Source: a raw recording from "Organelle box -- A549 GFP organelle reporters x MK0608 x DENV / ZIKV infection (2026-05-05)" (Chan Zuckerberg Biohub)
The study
Live A549 human lung adenocarcinoma cells carrying one GFP organelle marker and one mCherry virus reporter are imaged in 3D on a spinning-disk confocal. Wells combine the antiviral MK-0608, which blocks viral genome replication, or DMSO vehicle with no infection, dengue or Zika virus.

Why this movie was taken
It is one of many fields in the collection, and is uninfected with 30 uM MK-0608; sister wells are uninfected with DMSO and Zika-infected with DMSO. Top left: GFP-SEC61B, marking endoplasmic reticulum. Top right: label-free phase, one plane. Bottom left: mCherry pAL17, a Zika translocation sensor; from general knowledge, not the record, such sensors sit in the endoplasmic reticulum and move into the nucleus when cut by viral protease. Bottom right: merge, GFP green, mCherry magenta. Four frames, at 0, 6, 12 and 18 h after the first; 0.353 µm per pixel. GFP is a maximum projection that may miss part of the cells' depth. Fluorescence is shown at gamma 0.7 with fixed contrast and may saturate; bleaching, drift and focus are uncorrected. Cells can move, divide or detach unseen between frames.

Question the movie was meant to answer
How do the endoplasmic reticulum, the reporter's distribution and the cells look over 18 h with the drug and no virus?

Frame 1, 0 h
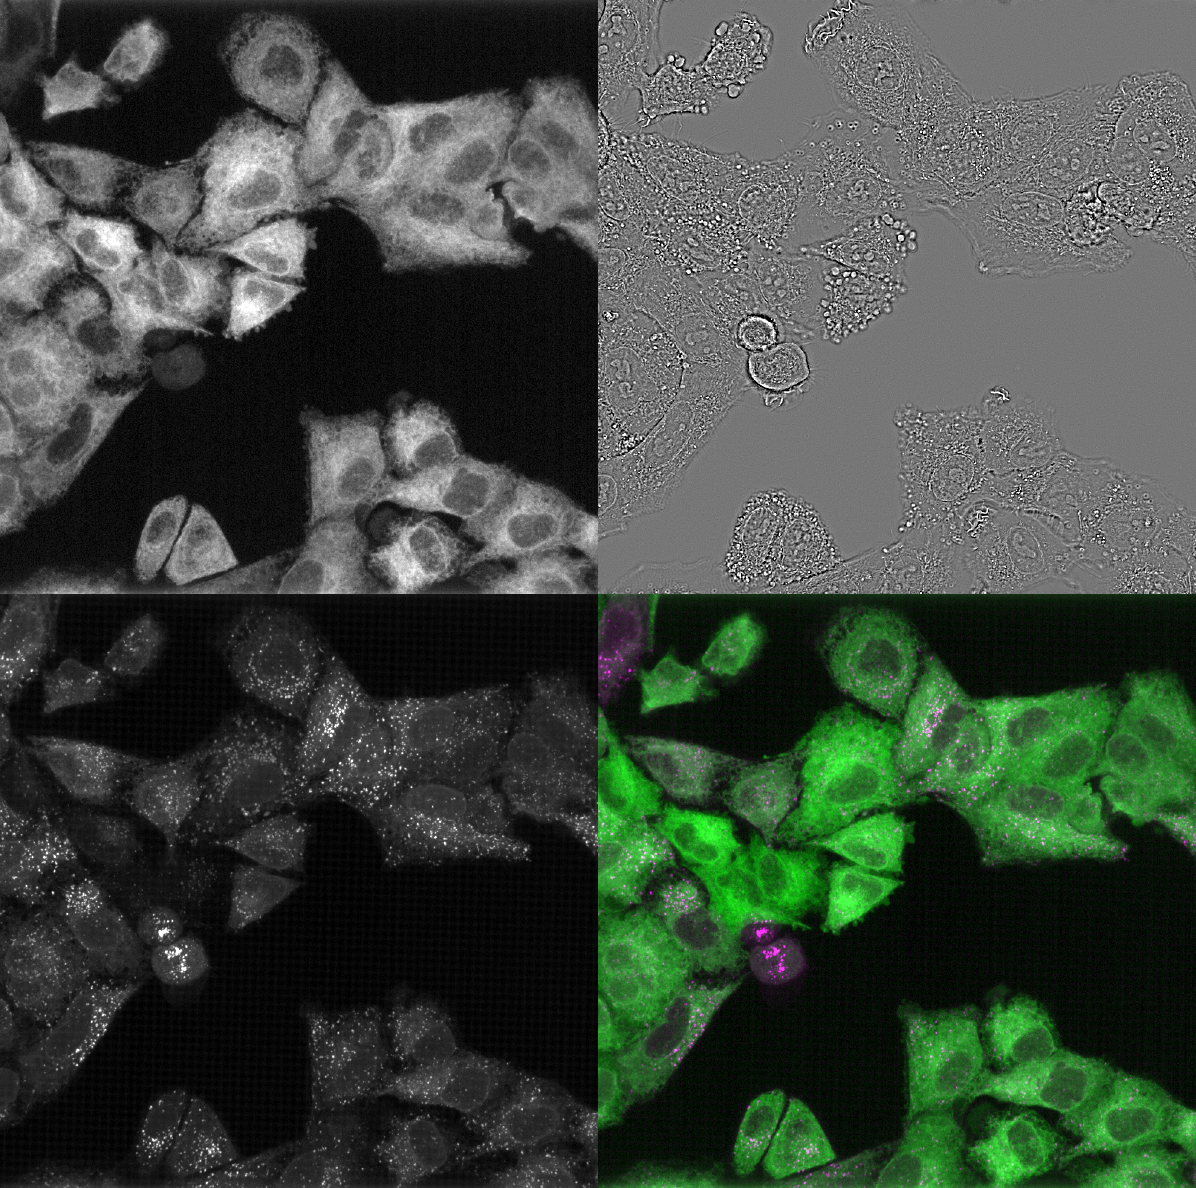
These A549 cells carry two readouts of one organelle. SEC61B belongs to the Sec61 channel that passes new proteins into the endoplasmic reticulum (ER), so GFP-SEC61B outlines that membrane network and the nuclear envelope continuous with it. The pAL17 sensor should stay tethered at the ER until the Zika protease cuts it and frees mCherry to enter the nucleus. MK-0608, a nucleoside analogue, stops the viral polymerase from copying RNA. With no virus, it has no viral target here, so the well tests whether the drug alone disturbs the ER, the sensor or the cells.

At the start, most cells are spread in epithelial islands, with about a third of the field open for them to move into. Their ER fills the cytoplasm, is often densest around the nucleus and thins toward the margins, leaving nuclei dim. The sensor also looks uncut: its diffuse signal is mostly cytoplasmic, with faint nuclear rims and a weak nuclear haze. Its many puncta largely lack matching GFP peaks; they are probably lysosomes, where mCherry outlasts acid and proteases. Expression of both markers varies between cells. Two rounded, refractile cells with little GFP-SEC61B and clumped mCherry may be dying, though mitotic rounding is possible. Bleb-like or vesicle-like bodies edge at least three compact pairs: one beside the rounded cells, an isolated pair at the upper left and one at the lower left. All three face open space, so free-edge membrane activity is as likely as stress or recent division.

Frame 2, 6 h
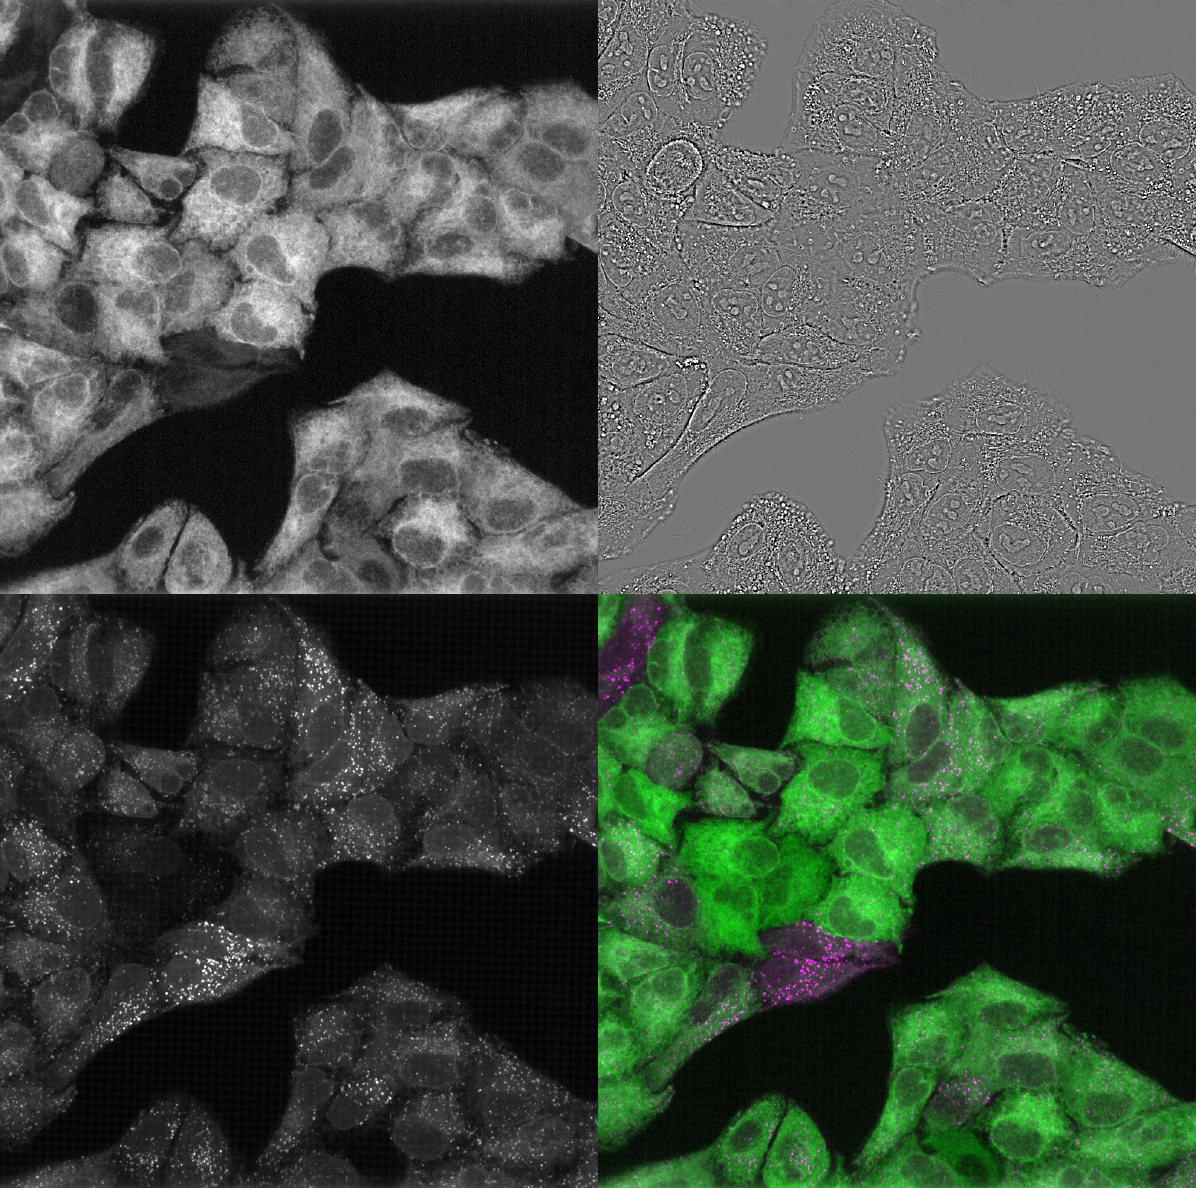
The cells keep spreading and moving as connected sheets under MK-0608, with no sign at 6 h that the drug has disrupted the ER. SEC61B still fills the cytoplasm and outlines nuclei. Both islands advance into the channel between them: the upper one by about 20 µm where it reaches farthest, the lower one by roughly 5 to 10 µm along a broad front, and open space falls from about a third to a quarter of the field.

The two rounded cells were probably not dying: where they sat, flat, nucleated cells now share their low GFP-SEC61B and abundant mCherry puncta, so they most likely re-spread, perhaps after dividing. The neighbouring bleb-edged pair has flattened into the island and lost most of its blebs. The upper-left pair has spread too, yet still carries blebs where it faces open space, so blebs may belong to free edges as well as to rounded or newly divided cells.

At the left, where two cells of modest SEC61B and fairly strong sensor lay at 0 h, there is now a rounded cell beside a compact pair of the same balance. One of the two has probably divided. The rounded cell has diffuse SEC61B and no clear nuclear shadow, suggesting mitosis with nuclear envelope breakdown. The sensor still leaves interphase nuclei dimmer than cytoplasm, with faint rims and cytoplasmic puncta, as expected without viral protease.

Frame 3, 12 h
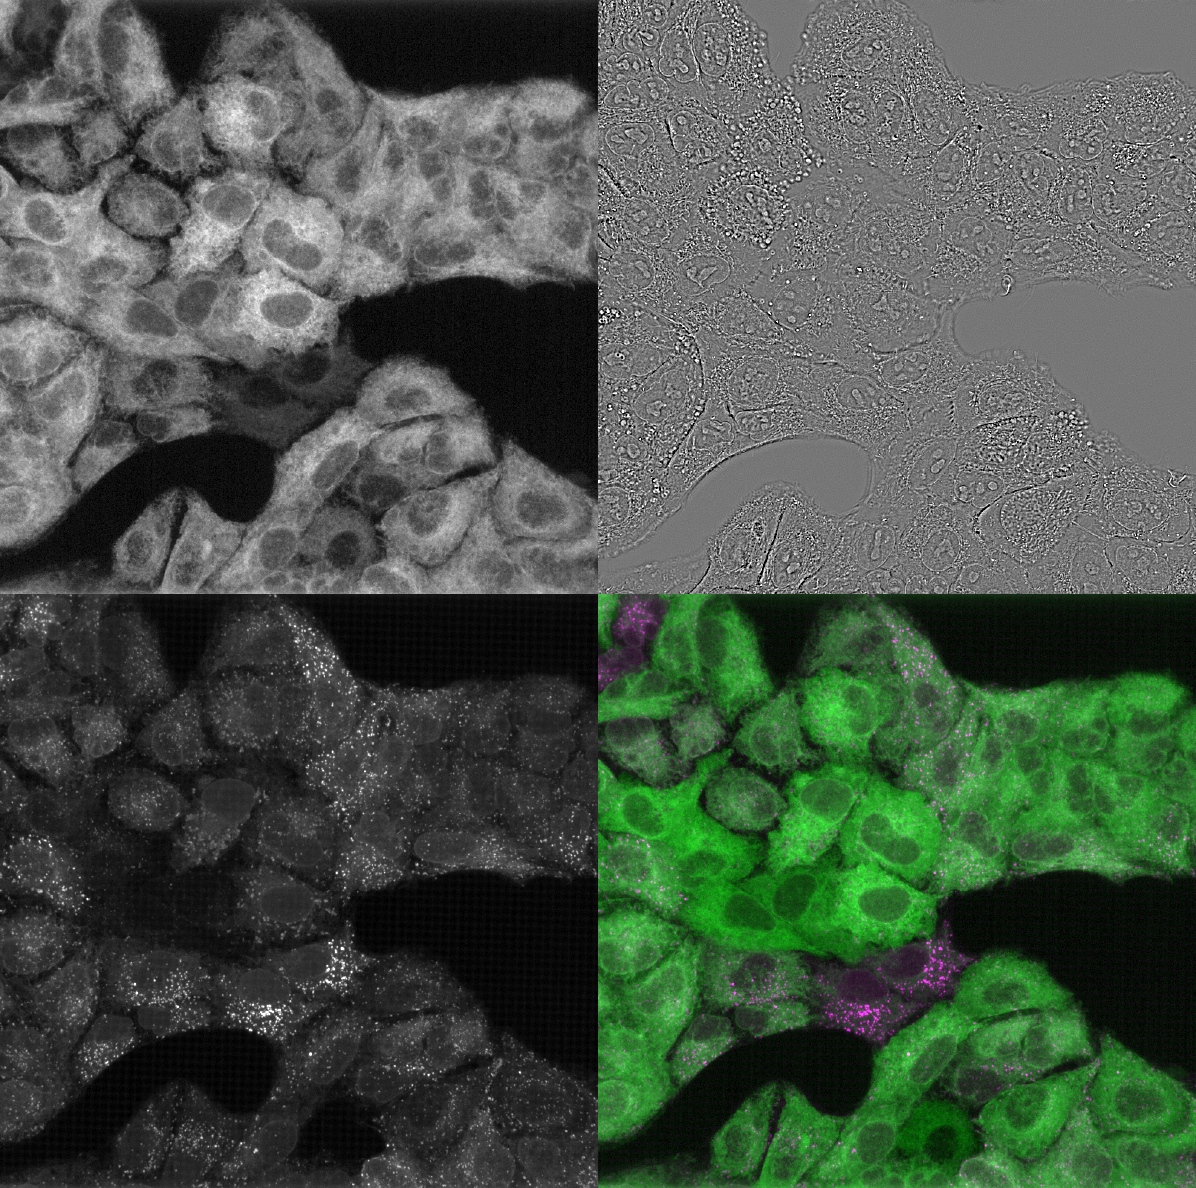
The two islands have joined into one sheet, so adhesion and migration are still working after 12 h under MK-0608. Both sides contributed: the SEC61B-poor, sensor-rich cells of the upper island moved out into the channel, and the lower island's front advanced to meet them. Their two dark nuclei now lie in the bridge, leaving the open channel split into two smoothly curved gaps. Crawling and spreading at the free edges probably drove this, since the cells stay flat with ER extending close to their margins.

The rounded cell is gone. Beside its former place, two smaller nucleated cells share its modest SEC61B and sensor balance and are probably its daughters. With the earlier compact pair now spread nearby, this group seems to have grown from two cells at 0 h to four, though no split was captured.

Blebs or vesicles still crowd the upper-left cells, mainly where they line the narrowing upper notch, as they did at 0 and 6 h, and they now also cover one compact cell just inside it. The movie does not tell whether this is normal edge activity or mild stress. The ER still outlines nuclei. Interphase nuclei carry a weak sensor haze, usually below cytoplasmic level and little changed from the earlier frames, so there is no new nuclear entry.

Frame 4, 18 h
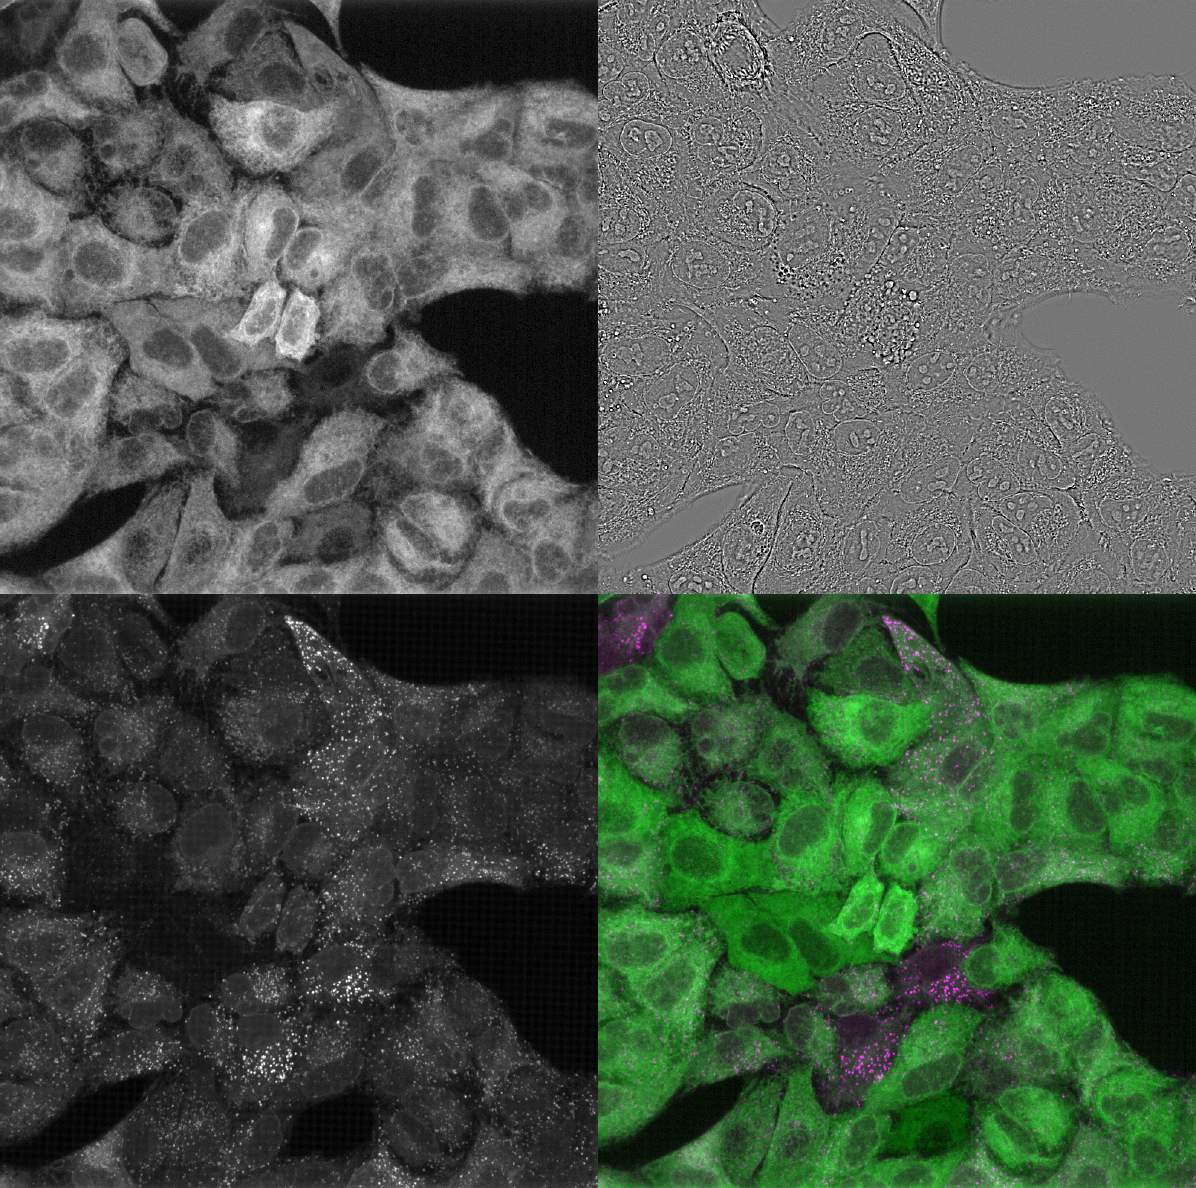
Cells keep covering free surface after 18 h under MK-0608, and division probably continues. Where a large SEC61B-rich cell bordered the bridge, two small SEC61B-rich cells now sit side by side, probably its daughters, though the split was unseen. Each already has a nuclear rim, so the envelope has re-formed, and their ER probably looks brighter because it is packed into compact cells. Just above, where a cell with a two-lobed or double nucleus lay at 12 h, another SEC61B-rich pair now stands with a clear border, perhaps also daughters. In the lower sheet, a straight dark band in SEC61B lies within a rounded group. Phase shows nucleoli and a nuclear outline there and a second nucleus alongside, so it is a flattened interphase nucleus rather than a metaphase plate.

The compact pair is crowded with blebs. The upper-left cells have lost most of theirs as the notch they lined closed, which fits blebs belonging to free edges and to compact, recently divided cells more than lasting stress. One upper-left cell has instead contracted into a compact form with a refractile rim; it may be rounding for division, but its fate is unseen.

The two SEC61B-poor cells have moved apart, their nuclei from about 19 to 29 µm, as the sheet fills most of the lower-left gap; the gap beyond the bridge remains largely open. ER remains continuous around nuclei, and the sensor stays cytoplasmic and punctate, without general nuclear entry.

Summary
These A549 cells carry GFP-SEC61B in the endoplasmic reticulum (ER) membrane and a sensor that should stay at the ER until the Zika protease cuts it. With no virus, MK-0608 has no viral polymerase to block, so the well tests tolerance of the drug. At 0 h the cells formed islands with open space between them, plus two rounded, SEC61B-poor cells. By 6 h flat cells with the same marker balance occupied that site, favouring re-spreading, perhaps after division, over death. Both islands advanced and joined by 12 h. By 18 h the sheet had closed the upper notch and most of the lower-left gap, and cell cover had risen from about 68 to 89% of the field, probably through crawling, spreading and division combined. A left-hand group that seems to grow from two to four cells by 12 h, and two SEC61B-rich pairs at 18 h, suggest continued cycling, although no split was captured. The ER filled the cytoplasm and outlined interphase nuclei throughout. The sensor remained cytoplasmic and punctate.

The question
With the sister wells for comparison, the movie answers this well for gross effects. The ER kept its perinuclear and peripheral distribution, with no obvious collapse or widespread vacuolation, and nuclei mostly stayed dimmer than cytoplasm for the sensor (about 0.7 of its level, much as in uninfected DMSO cells). In Zika-infected DMSO fields, many cells instead gather SEC61B into bright compact masses beside the nucleus and fill their nuclei with sensor from 6 h onward, so the sensor does respond and neither change occurs here. A similar ER-anchored reporter enters nuclei after flavivirus protease cleavage (PMC9640912). Growth of cover was not visibly slower than in two DMSO fields (about 65 to 83% and 59 to 87%), though another drug field gained less (72 to 82%). Few fields, different starting densities and six-hour gaps leave small effects on division, brief events or subtle ER changes open. No clear death was seen.

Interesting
1. Marker balance seems to stay with cells. Two SEC61B-poor, sensor-rich cells remain recognisable from 6 to 18 h and probably descend from the rounded pair at 0 h; others show almost no sensor, including one in the lower sheet from 6 to 18 h. Expression may be heritable, and sensor-poor cells could miss infection. Confidence is moderate. Lineage tracking and clonal sorting would test it.

2. Sensor puncta mostly lack SEC61B peaks and keep a steady density, similar in DMSO, so they need neither virus nor drug. They could be lysosomes: red fluorescent proteins that resist proteolysis accumulate there in mammalian cells (PMC9385206). Sensor aggregates remain possible. Confidence in lysosomes is moderate. LysoTracker or LAMP1 colocalisation, then blocking autophagy, would separate these.

3. Blebs come and go. They edge compact pairs at 0 h, line the upper-left free edge until it closes, and cover a compact pair at 18 h. Similar blebs edge cells in the DMSO wells, so the drug is not required. They may mark free edges and re-spreading after division; imaging stress remains possible. Confidence is moderate that they are not drug-specific, low on their cause. Five-minute imaging with a chromatin marker would test it.

